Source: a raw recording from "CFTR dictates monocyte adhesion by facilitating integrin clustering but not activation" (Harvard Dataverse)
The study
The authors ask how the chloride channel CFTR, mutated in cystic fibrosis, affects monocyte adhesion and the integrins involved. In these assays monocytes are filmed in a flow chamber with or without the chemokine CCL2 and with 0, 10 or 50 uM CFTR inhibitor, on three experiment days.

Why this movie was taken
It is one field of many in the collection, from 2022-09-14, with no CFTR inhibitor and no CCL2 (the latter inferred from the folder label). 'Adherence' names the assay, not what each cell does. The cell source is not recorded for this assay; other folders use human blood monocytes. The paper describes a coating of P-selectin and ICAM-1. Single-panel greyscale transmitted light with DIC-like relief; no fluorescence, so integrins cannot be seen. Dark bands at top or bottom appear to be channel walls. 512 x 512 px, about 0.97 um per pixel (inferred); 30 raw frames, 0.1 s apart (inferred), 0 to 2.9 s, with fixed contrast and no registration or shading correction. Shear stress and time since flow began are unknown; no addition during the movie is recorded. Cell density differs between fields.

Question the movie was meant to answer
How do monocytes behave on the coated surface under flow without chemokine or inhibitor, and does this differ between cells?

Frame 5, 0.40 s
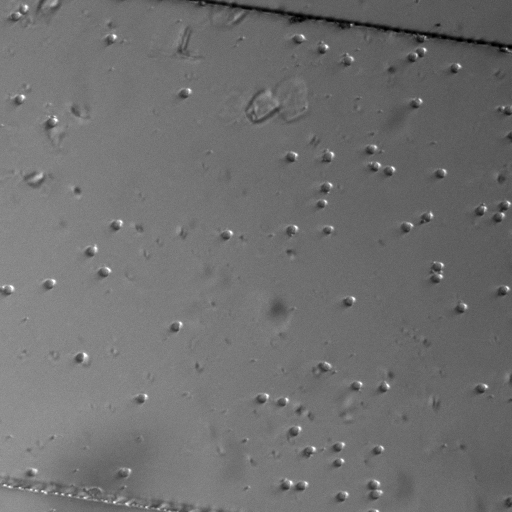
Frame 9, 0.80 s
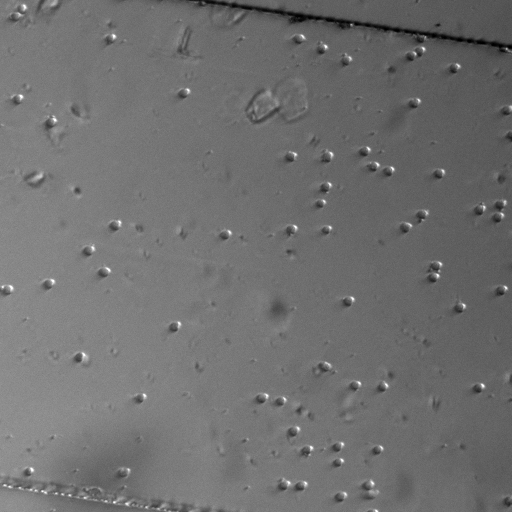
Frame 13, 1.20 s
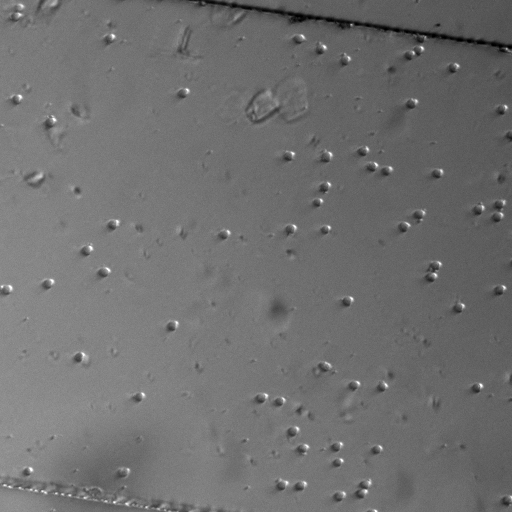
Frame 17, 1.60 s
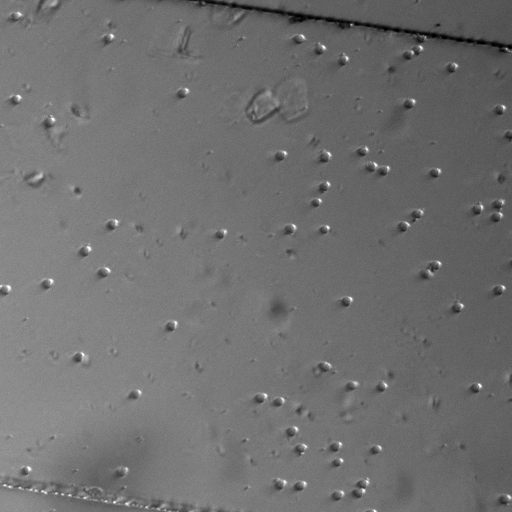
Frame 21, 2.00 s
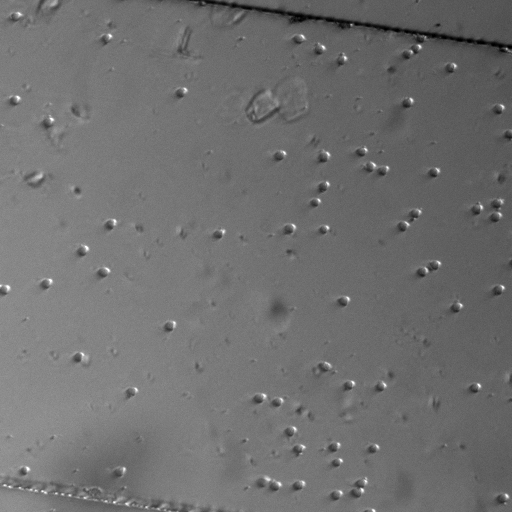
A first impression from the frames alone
One monocyte orbits a slower neighbour while the gap opens and a small body appears between them. The two cells begin touching, side by side across the flow. One swings through most of a right angle until it lies downstream of the other, moving fastest at 1.5-1.6 s. The centre distance grows from about 10-11 to 17-18 um, and a small body becomes visible in the gap and moves with the downstream cell. Simple overtaking would leave the cell on its own flow line, but this cell moves across the flow and ends in line with its neighbour. A stretching membrane tether or a platelet bridge would give this path. An off-centre tether to the coating or a glancing deflection could also do so. No link is resolved.

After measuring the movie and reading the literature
One monocyte swings in behind a slower neighbour
In one pair of monocytes rolling in a flow chamber, the faster cell passes its neighbour and then jumps and drifts sideways towards that neighbour's path with a tiny body in the gap, but jumps in general are not aimed at neighbours and no link can be seen.

What would decide this was not available: no platelet or membrane label, no blocking, and no resolved strand. Two tests that could be run came out against a link. The slower cell does not respond to the swing, and forward jumps near neighbours are no more often towards the neighbour than away, 14 of 28.

What is seen, in one pair: two monocytes roll side by side on a surface reported to carry P-selectin and ICAM-1. The reader saw one orbit the other. The movement is real but is two movements. For 1.5 s the faster cell simply rolls past, with almost no net sideways shift, while centre distance grows from 11.8 to 13.0 px. Between frames 16 and 17 it leaps 3.9 px downstream and 1.9 px towards the neighbour's track, then drifts inward about 4 px more. The pair axis turns 88 degrees and the gap opens to 18.1 px, ending 18 degrees off line. Its net sideways shift is the largest of 55 cells in the field, but its single step is only the third largest there. The stage was still and the other cells did not surge.

Small bodies lie between the cells from the first frame and seem to belong to the slower cell. The one seen late keeps its distance from the departing cell; a body carried forward on the slower cell's surface is not fully excluded.

For a link: the leap is nearly tangential to the neighbour, and three of 68 overtaking pairs, in three of five rolling movies, converge by 5 px or more, all three with a small body in the gap, which about one pair in six has. That comparison followed seeing those cases, and nothing remains without them. At 3 px or more, 5 pairs go inward and 6 outward.

Against: an isolated cell drifts 5.1 px sideways with nobody beside it, and large shifts are no commoner near neighbours, 7 of 457 against 1 of 122. Close neighbours also deflect each other weakly, inward ahead and outward behind, vanishing beyond 20 px; flow round an obstacle plus contact would do that.

The likeliest reading is an ordinary bond break by a roller with an off-centre hold on the coating, beside a body-carrying neighbour. Forward jumps on tether breakage, and beads on tethers, are known for neutrophils on P-selectin (PMC4928115). What is new is the description of the pair, not a mechanism. The source paper could not be opened; its record mentions nothing like this.

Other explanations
1. Off-centre bond from B to the coating (the lead reading, about 45%). For: an isolated roller in the same movie at (143,398) shifts 5.1 px sideways, with a 1.29 px sideways step. From frame 16 a fixed-pivot arc fits B to 0.11 px against 0.28 px for a linearly growing distance to A, though its 73 px radius is only a gentle curve. Sideways steps of 1.8 px or more occur without regard to neighbours' side: 7 in five movies, 3 towards and 4 away. Against: 0 of 122 cells more than 25 px from a neighbour make such a step, while 2 of 203 at 16-25 px and 5 of 457 nearer do; these counts are too small to separate.

2. Passive flow round the neighbour plus glancing contact (about 20% as main cause; very likely a contributor). For: in four other rolling movies a faster cell ahead of a neighbour within 20 px drifts inward (0.38, 0.21 and 0.21 px per 0.5 s at 8-13, 13-16 and 16-20 px), and a faster cell behind drifts outward (0.65, 0.21 and 0.15); nothing at 20-30 px. That is what streamlines and steric exclusion give. Against: far smaller than 1.86 px in one 0.1 s step, and 68 overtaking pairs show no net convergence (median -0.08 px).

3. Brief link through a small body (about 25%), as above.

4. Drift, frame splice or global flow pulse (<2%): static features do not move, and the median step of all cells is unchanged at frame 16-17 (0.23 px).

Separate question, the body: it may be an A-borne satellite carried forward as A rolls (about 20%). It moved 2.4 px while A moved 1.0, just beyond the twofold limit for a rolling surface, and A visibly carries satellites.

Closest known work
Nearest paper opened: PMC4928115 (passages read). Neutrophils rolling on P-selectin: breaking one tether gives a reproducible forward microjump, and tethers can carry grape-like structures. Same: a sudden jump on P-selectin, small bodies. Differs: cell to substrate, no neighbour and no sideways swing in the passages read. What is left as new is one described pair, with two similar ones, in which the jump bends towards a neighbour; not a shown mechanism.

PMC8230032 (passages read): review of neutrophil tethers, citing direct DIC imaging of neutrophil tethers to platelets under flow (Schmidtke and Diamond 2000) and secondary capture (Kunkel 1998, reference list). Differs: no rotation of a rolling pair in the passages read. Schmidtke and Diamond, PMC2174847, could not be opened.

PMC3656870 (abstract only): THP-1 membrane tethers on VCAM-1, by AFM.

PMC3110418 (abstract only): sideways displacement of rolling cells on asymmetric receptor patterns, a substrate cause of lateral drift.

PMC3281875 (abstract only): local flow around adherent cells and cell-cell interaction, relevant to the streamline rival.

PMC3192052 (abstract only): monocyte-platelet aggregates, which makes platelets plausible but is not a test.

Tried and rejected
- Circular orbit of growing radius about A over the whole movie: residual 0.71 px, rejected as a single motion.
- Correlated steps of the two cells as a sign of tension: none.
- Jumps aimed at neighbours in general: 14 of 28 towards with a neighbour within 16 px, 12 of 20 at 16-25 px, 5 of 15 beyond 25 px.
- More large sideways shifts near neighbours: 7 of 457 against 1 of 122 isolated, p = 1.0.
- Large pair rotation as the signature: rotations of about 40-80 degrees also occur in pairs without strong convergence, so sideways convergence was used.
- General attraction to the neighbour's line: inward drift ahead is matched by outward drift behind, so flow or steric.
- My first version said no isolated cell makes such a step; that held only because cells 16-25 px from a neighbour were left out, and two of those in this movie make one as large.
- A check looked at the wrong crop and its drift estimate was spoiled by a moving cell; redone in checks.
- Raw data: no averaging or projection was used, so neither can create this. The 3 s excerpt can: it hides how the pair met and how it ended, and favours pairs caught mid-event. DIC shading shifts apparent centres by a constant, and the blurred frame 17 limits that step's precision. Pairs share cells, so tests are optimistic.

